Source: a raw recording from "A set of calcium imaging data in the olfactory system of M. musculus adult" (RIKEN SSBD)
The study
In vivo two-photon GCaMP imaging of the adult mouse olfactory system (sensory neurons, their axon terminals in glomeruli, mitral/tufted cells), comparing activity during nasal airflow and during odors at several dilutions.

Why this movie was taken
It is one trial of a concentration series that also has octylamine, 'Pna' 1:2700 and a blank. Here the odor is 'Pna' (probably phenethylamine) 1:100, read from the file label. The mouse is living and tracheotomized, with artificial sniffing, one cycle per 0.6 s (inferred). GCaMP3 reports calcium in mitral/tufted cells, inferred to be dendrites in glomeruli. Both panels show the same 509 x 24 µm strip. Top: gray fluorescence. Bottom: dF/F against the mean of 48-53 s (black no change, red +30%, yellow +80%, white +150% or more, blue -25%, cyan -50%). 207 frames, 0.106 s apart, each the mean of 3 scans, cover 48.0-69.8 s of a 73 s recording. Stimulus times are not recorded; onset near 55 s is inferred from other trials and unconfirmed here. Blurred 4 µm; no motion or bleaching correction, so drift or focus shifts can mimic signal.

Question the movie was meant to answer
Does mitral/tufted calcium signal change during the trial with this odor and dilution, and if so where, when and in which direction?

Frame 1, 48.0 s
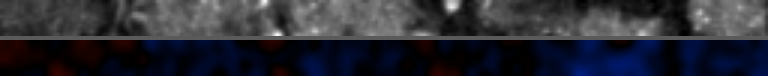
This strip of living olfactory bulb probably crosses a row of glomeruli, where the axons of sensory neurons expressing the same odorant receptor converge on the apical dendrites of mitral and tufted cells. Odor binding depolarizes the sensory neurons, and their glutamate release excites these dendrites. Calcium then enters through voltage-gated channels and NMDA receptors, and GCaMP3 reports it. Periglomerular and short-axon cells inhibit the same circuit, so a glomerulus can be excited or suppressed. Airflow alone can also drive sensory neurons, partly through their mechanosensitivity, so sniffing may pace activity before any odor arrives. The trial asks which glomeruli respond to a strong dose of Pna (1:100), and in which direction.

At present the dendrites appear to be at rest, in the presumed pre-odor period. GCaMP3 fills broad patches of grainy neuropil, separated by dark gaps that are probably vessels or unlabelled juxtaglomerular cells; the few compact bright spots may be labelled somata or thick dendrites. Calcium lies near its reference level almost everywhere. The clearest departure is a modest dip in the partly dark neuropil next to the last glomerulus, with faint rises at the opposite end. A trough in the sniff cycle could explain the dip, but one frame cannot separate that from noise or a small focus shift.

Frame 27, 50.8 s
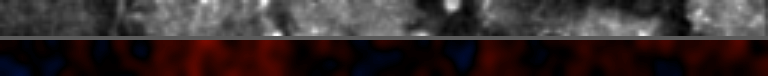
The mitral and tufted dendrites pulse around rest at a steady 0.6 s rhythm, with no sustained response, as expected if the odor has not yet arrived. Calcium rises and falls once per cycle in every glomerulus, so activity is paced by the artificial sniff. In the last glomerulus and the partly dark neuropil beside it the swings are about 5% either side of reference; in the second they are nearer 3-4%, with a slightly larger pulse at 50.8 s, and in the first and third they are weaker. The dip seen beside the last glomerulus at 48.0 s was one trough of this rhythm.

Each glomerulus pulses across its whole width, which fits dendrites sharing receptor input and, as known from other work, gap-junction coupling and glutamate spillover between sister cells. Airflow probably supplies the drive: even without odor, sensory neurons lock to the sniff, at least partly through mechanosensitivity [PMC7378796]. The anatomy stays in place, so a large tissue shift is unlikely, though slight sniff-linked focus changes could contribute at this amplitude.

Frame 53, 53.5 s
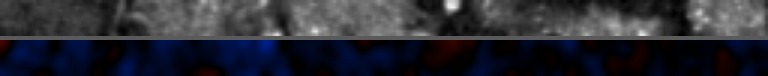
The mitral and tufted dendrites are still in their resting rhythm, and no glomerulus shows a sustained odor response. Every glomerulus repeats once per 0.6 s cycle, which fits airflow pacing. Probably each airflow pulse briefly raises sensory-neuron glutamate release, and calcium then falls as input wanes and local inhibition acts. The second glomerulus also sinks slowly by a few percent between about 51.5 and 53.5 s, so its pulses ride on a wandering baseline.

The glomeruli are not in step. The last one and its neighbour peak first, and the second follows about 0.1 s later, cycle after cycle, before any odor. Such a fixed order argues against a field-wide brightness change and fits the range of inhalation-locked latencies known among mitral and tufted cells [PMC6597857]. The blank trial has the same lag, so it belongs to airflow drive rather than odor. The low values at 53.5 s are a trough of the rhythm, not odor-evoked suppression.

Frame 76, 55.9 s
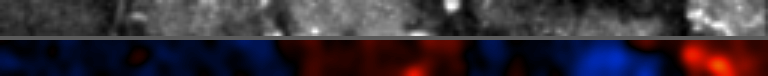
The mitral and tufted dendrites now leave their resting rhythm and respond in opposite directions, most likely because Pna has reached the epithelium. In the last glomerulus, the sniff-paced pulses at 55.5 and 55.9-56.0 s are about three times as tall as before, with a fall almost to rest between them at 55.7 s. The rise is strongest, about +45%, along a branching process at the glomerulus edge, probably a thick dendrite driven harder than its neighbours, so shared input and coupling do not equalize all branches. The third glomerulus rises weakly, while a hotspot at its far border climbs to about +30%.

The neuropil beside the last glomerulus weakens its pulse at 55.4-55.5 s, then sinks to about -15% with no pulse at 55.9 s. Its ongoing airflow drive has probably been switched off. Local interneurons could do this, but other work finds that mitral/tufted suppression usually goes with reduced glutamate input [PMC8059884], so Pna may be silencing the sensory neurons instead. The second glomerulus also misses its expected pulse near 55.5 s. The blank trial lacks the edge response, the hotspot and the suppression, which ties them to odor and makes a chance focus shift unlikely.

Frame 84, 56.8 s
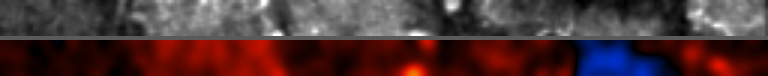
The odor response is sniff-gated wherever it is excitatory. In the last glomerulus calcium peaks at 56.0 s, falls close to reference by 56.4 s and peaks again at 56.6-56.7 s, one 0.6 s cycle later. The edge dendrite keeps about +20% in that trough, so its calcium clears less completely between pulses or its drive is stronger. The hotspot bordering the third glomerulus also pulses while building, with successive peaks of about +46% and +58%; it is probably a strongly driven tufted-cell process or soma.

The second glomerulus gives a small pulse at 56.1 s, stays near reference, then rises across its whole width to about +17% at 56.8 s. This need not be a response to Pna: in the blank trial the same glomerulus jumps earlier and higher, to about +38% near 56.3 s. Something other than odor, such as a changed airflow or trace odor when the delivery switches, probably drives it, and Pna seems to hold it down and delay it.

Calcium in the suppressed neuropil stays near -15%, and its sniff pulses have vanished. Losing the rhythm as well as the level points to lost drive rather than a focus shift.

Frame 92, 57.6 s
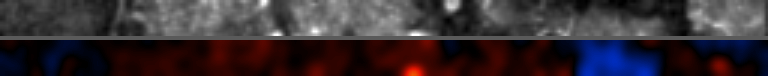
The mitral and tufted dendrites keep following the sniff, and the second glomerulus's rise proves to be pulsed rather than a plateau. Its calcium falls across its width by 57.1 s, rises again to about +14% near 57.4 s and is fading now. The last glomerulus reaches a trough at 57.0 s, peaks near 57.2 s and is back at reference by 57.5 s. The second peaks roughly 0.15 s later in each cycle, close to the lag of about 0.1 s it already had at rest, so odor has not created this phase difference.

The edge dendrite stays above its surroundings but drops in the troughs, so it too is paced. Its peaks step down from about +44% to +32%, which suggests receptor adaptation or recruited inhibition.

The suppressed neuropil stays near -15% and flat through these pulses. Tonic inhibition or silenced sensory input could each explain that. The hotspot swings between about +40 and +60% with each sniff, and the present low value is a trough.

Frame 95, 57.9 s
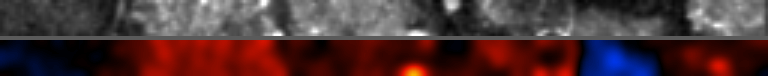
The mitral and tufted dendrites receive another sniff-paced pulse of drive. In the last glomerulus, calcium along the edge dendrite peaks at 57.8 s and is already easing at 57.9 s. The second glomerulus barely moves before 57.7 s, then rises across its width to about +18-19% and is near its peak at 57.9 s, following the last one as it did at rest. This pulse is stronger than the one before it, so the drive to this glomerulus is not simply adapting away. In the blank trial its pulses instead start high and decline, so Pna may be holding back the early ones.

The hotspot peaks again at about +70% at 57.8 s, higher than on earlier sniffs, probably because each pulse adds calcium before the last has cleared. The neuropil of the fourth glomerulus now rises to about +17% right up to a sharp border with the suppressed neuropil, which stays near -15%. So sharp a border suggests two neighbouring glomeruli with different receptor input, one driven and one silenced.

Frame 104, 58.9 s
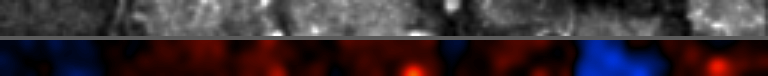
The mitral and tufted dendrites go through more sniff-paced cycles. Calcium in the last glomerulus is back at reference by 58.2 s, peaks near 58.4-58.5 s, is slightly below reference at 58.8 s and is rising at 58.9 s. The second glomerulus is at its minimum at 58.3-58.4 s, reaches about +19% by 58.6 s, most strongly on the side facing the third, and is falling as the last one recovers. Opposite directions at the same moment rule out a field-wide brightness change. Since this lag was already present at rest, it reflects when airflow drive reaches each circuit rather than an odor-specific delay. The rise is somewhat faster than the fall, probably because input arrives as a burst while calcium clearance and GCaMP3 decay are slower.

The hotspot falls to about +46%, returns to about +70% and falls again, so it now pulses on a raised baseline rather than continuing to build. The suppressed neuropil stays near -15% and shows no sniff pulses, which again fits lost airflow drive better than a focus shift, since a focus shift alone should not erase the rhythm.

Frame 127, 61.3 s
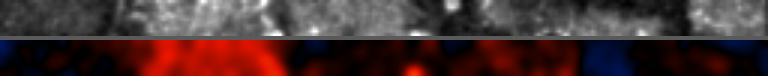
The odor-period pattern holds through 61.0 s, then breaks in several places at once, probably because Pna is ending, although its offset time is not recorded. Until then the last glomerulus pulses once per sniff, cresting near 59.0, 59.6, 60.2 and 60.9 s. The second does the same about 0.15 s later, with peaks that decline from about +15% to +10%. The suppressed neuropil stays flat near -15%.

At 61.3 s the last glomerulus fails to rise at the moment its next pulse should begin, and the edge dendrite is down to about +9%. The suppressed neuropil recovers to about -4%, and the second glomerulus surges to about +24% across its width. If Pna was both exciting the edge dendrite and holding back the suppressed neuropil, its loss would undo both. The surge could be an offset response, but in the blank trial the second glomerulus is still being driven at this stage, so release from Pna's restraint is the simpler reading. The anatomy stays in place, which argues against large drift.

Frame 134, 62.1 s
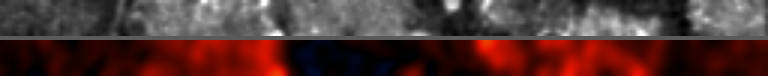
The bulb is probably passing from odor drive to its after-effects, with excitation and suppression both reversing. The second glomerulus's mitral and tufted dendrites fire their largest burst so far: calcium climbs across the whole width to about +53% by 61.5 s, highest on the border facing the third glomerulus, then drains to about +17% by 62.1 s. The first glomerulus rises with it, by about 9%. In the blank trial the second glomerulus keeps pulsing until about 62.3 s without Pna, so the burst is probably that odor-independent drive breaking through as Pna's restraint lifts. A true offset response remains possible.

The suppressed neuropil regains its sniff rhythm: it nears reference at 61.4 s, troughs near -8% at 61.8 s and then swings to about +17% by 62.1 s as the adjoining fourth glomerulus rises. Post-inhibitory rebound, or airflow drive returning to rested receptors, would fit. The last glomerulus skips its pulse near 61.4 s, dips at 61.8 s and then gives a small one at resting size.

The hotspot, long sustained, fades toward +15%, as expected if odor input is ending. These staggered changes argue against field-wide drift.

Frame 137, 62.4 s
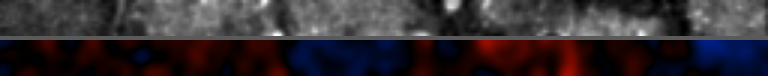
The mitral and tufted dendrites are between airflow pulses, and the second glomerulus is relaxing after its burst as calcium is cleared. There, calcium drains across the whole width from about +17% to near reference by 62.4 s, last at the border facing the third. A decay over a few hundred milliseconds fits clearance plus GCaMP3's own slow off-rate. In the blank trial this glomerulus also returns to reference at about this time, so its odor-independent drive is probably ending too.

The last glomerulus falls to about -6%, no deeper than its troughs at rest, so this is an ordinary sniff trough rather than an undershoot left by odor. The third eases a few percent below reference.

The previously suppressed neuropil drops from about +17% to near reference in the same trough. It has not returned to its odor-period level, which supports the view that the suppression has lifted. A narrow process bordering the fourth glomerulus stays raised, so that circuit keeps some extra drive.

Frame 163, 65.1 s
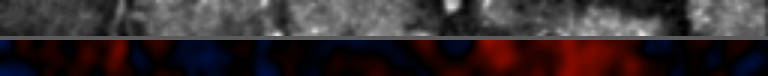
The mitral and tufted dendrites have settled into an after-odor state, with sniff pacing restored everywhere and its strength redistributed. The formerly suppressed neuropil and the adjoining fourth glomerulus pulse every 0.6 s. In the neuropil the first crests reach about +18%, two to three times their resting height, and fall to about +10% by 65.1 s; the troughs at 62.4, 63.0, 63.6 and 64.2 s come back near reference. Airflow drive, abolished during odor, has therefore returned with a boost that wears off over seconds, as expected from post-inhibitory excitability or from receptors recovered during a quiet period. Octylamine 1:100, which suppresses the same neuropil, leaves a similar rebound.

The second glomerulus instead slips below reference, its troughs reaching about -7% and its pulses small. Lingering inhibition, receptor adaptation or activity-dependent potassium currents are possible, but the blank trial and octylamine 1:100, which evokes no burst there, show a similar late decline, so the burst is not needed to explain it. The opposite slow trends of the two regions argue against field-wide drift.

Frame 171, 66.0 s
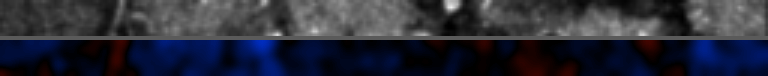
The mitral and tufted dendrites remain in their after-odor state, with airflow pacing most of the row while the second glomerulus stays slightly depressed. In the formerly suppressed neuropil, calcium is high at 65.1 s, near reference by 65.5 s, high again at 65.7 s and just below reference at 66.0 s. The crests are now below +10%, so its rebound is fading toward the resting rhythm. The last glomerulus crests weakly near 65.6-65.7 s, then falls to about -8%, an ordinary sniff trough.

The second glomerulus is near reference at the crest of 65.1 s, then sits at about -5 to -7%, with only a weak pulse. It is lowest at the border facing the third, at about -10%. Mild inhibition, adaptation or bleaching could each produce so small a decline.

A thin process beside the first glomerulus has brightened in place, so its calcium is probably rising while its neighbours stay level. The same process brightens when octylamine is given, which suggests a live dendrite rather than a displaced edge.

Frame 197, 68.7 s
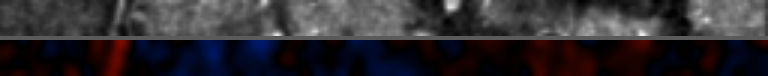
The mitral and tufted dendrites stay in the after-odor state, and most glomeruli have returned to airflow pacing at close to resting strength. Calcium in the formerly suppressed neuropil and adjoining fourth glomerulus pulses once per 0.6 s, with crests in the neuropil sinking from about +10% at 66.2 s to +5-6% by 68.5 s, so the rebound has nearly run out. The last glomerulus swings about 5-6% either side of reference in the same rhythm, as it did before odor.

The second glomerulus pulses weakly on a lowered baseline of about -6%. Because a similar decline appears in the blank trial, it says little about Pna; adaptation, mild inhibition or bleaching could hold it down.

The process beside the first glomerulus continues to brighten without moving, and pulses with the sniff. That suggests slow calcium build-up in one dendrite under paced drive, though a slow focus change could also raise it.

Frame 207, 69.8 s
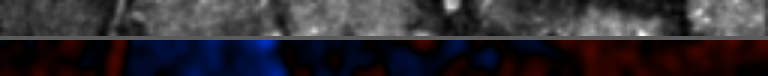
The mitral and tufted dendrites end the trial close to their resting rhythm, with a small persistent depression in the second glomerulus. In the last glomerulus, calcium falls to about -7% at 69.0 s, rises to +5% by 69.2 s, sinks again at 69.5 s and is raised at 69.8 s, matching its swings before odor. The formerly suppressed neuropil follows with pulses of about the same size, so both its silencing and its rebound have essentially ended. Airflow therefore still drives these circuits, though sniff-linked tissue movement could contribute slightly.

The second glomerulus swings only between about -5 and -8%, so its airflow pulses remain blunted. Lingering inhibition or adaptation is possible, but a similar late decline in the blank trial means Pna need not have caused it, and bleaching may add to it.

The process beside the first glomerulus remains raised and pulses with the sniff, peaking somewhat later than the last glomerulus. It has brightened in place, so a slow calcium rise in a dendrite is likelier than sideways movement.

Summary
Sensory neurons excite mitral and tufted dendrites in glomeruli, local interneurons restrain them, and GCaMP3 reports the resulting calcium. From 48.0 to about 55 s the dendrites pulse every 0.6 s with the artificial sniff, by roughly 5% or less, the second glomerulus lagging the last by about 0.1 s. From 55.3 s, presumably as Pna arrives, the last glomerulus's pulses grow, reaching about +45% along an edge dendrite. A hotspot bordering the third glomerulus climbs to about +70%, and the neuropil beside the last glomerulus loses its pulses and sinks to about -15%. The second glomerulus pulses to about +19% from 56.8 s. At 61.3-62.1 s the pattern reverses, probably at odor offset: the second glomerulus bursts to about +53%, the edge dendrite and hotspot subside, and the suppressed neuropil regains its pulses. These rebound to about +18%, then fade toward resting size by 69.8 s, while the second glomerulus sits near -6%. Receptor input and local inhibition probably shape these patterns together.

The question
Yes, calcium changes in both directions, by location. Excitation at the hotspot and edge dendrite, with flat suppression beside the last glomerulus, fills 55.9-61.0 s. The blank trial has none of these, and Pna 1:2700 has all three, with the edge response weaker and the suppression slightly shallower; the hotspot is not weaker at the lower dose. They are therefore probably odor effects. The hotspot barely responds to octylamine, while the edge dendrite responds at both its doses and the suppression recurs at its 1:100 dose. The second glomerulus is different: in the blank it rises earlier and higher, to about +38% from 56.3 s until about 62.3 s, so its excitation is not a response to Pna. Its late decline also occurs in the blank. Limits: one trial per condition, unrecorded stimulus times, imaging planes that may differ slightly between trials, and percentages that understate true changes because the detector offset was not removed.

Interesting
1. Pna may restrain an odor-independent drive to the second glomerulus. Its pulses are smaller than in the blank, it bursts at 61.3-61.5 s, and octylamine 1:100 abolishes nearly all its excitation. Release from restraint would explain the burst; a true offset response is the alternative. Confidence is moderate, because only one blank was available. Test: repeat blanks with logged valve times and airflow, and vary odor duration.

2. The neuropil beside the last glomerulus loses its sniff rhythm during odor, then rebounds. Pna may silence its sensory neurons, or interneurons may shut it down; other work finds mitral/tufted suppression usually mirrored in glutamate input [PMC8059884]. The suppression is fairly secure, since it recurs at 1:2700 and a focus shift should not erase the rhythm. Test: image sensory terminals or glutamate there, and silence periglomerular or short-axon cells.

3. The second glomerulus peaks about 0.1 s after the last one before, during and after odor, and also in the blank. The lag therefore reflects airflow timing and does not by itself carry odor identity; the increase to about 0.15 s during odor is too near one frame to trust. Test: scan faster with recorded airflow.

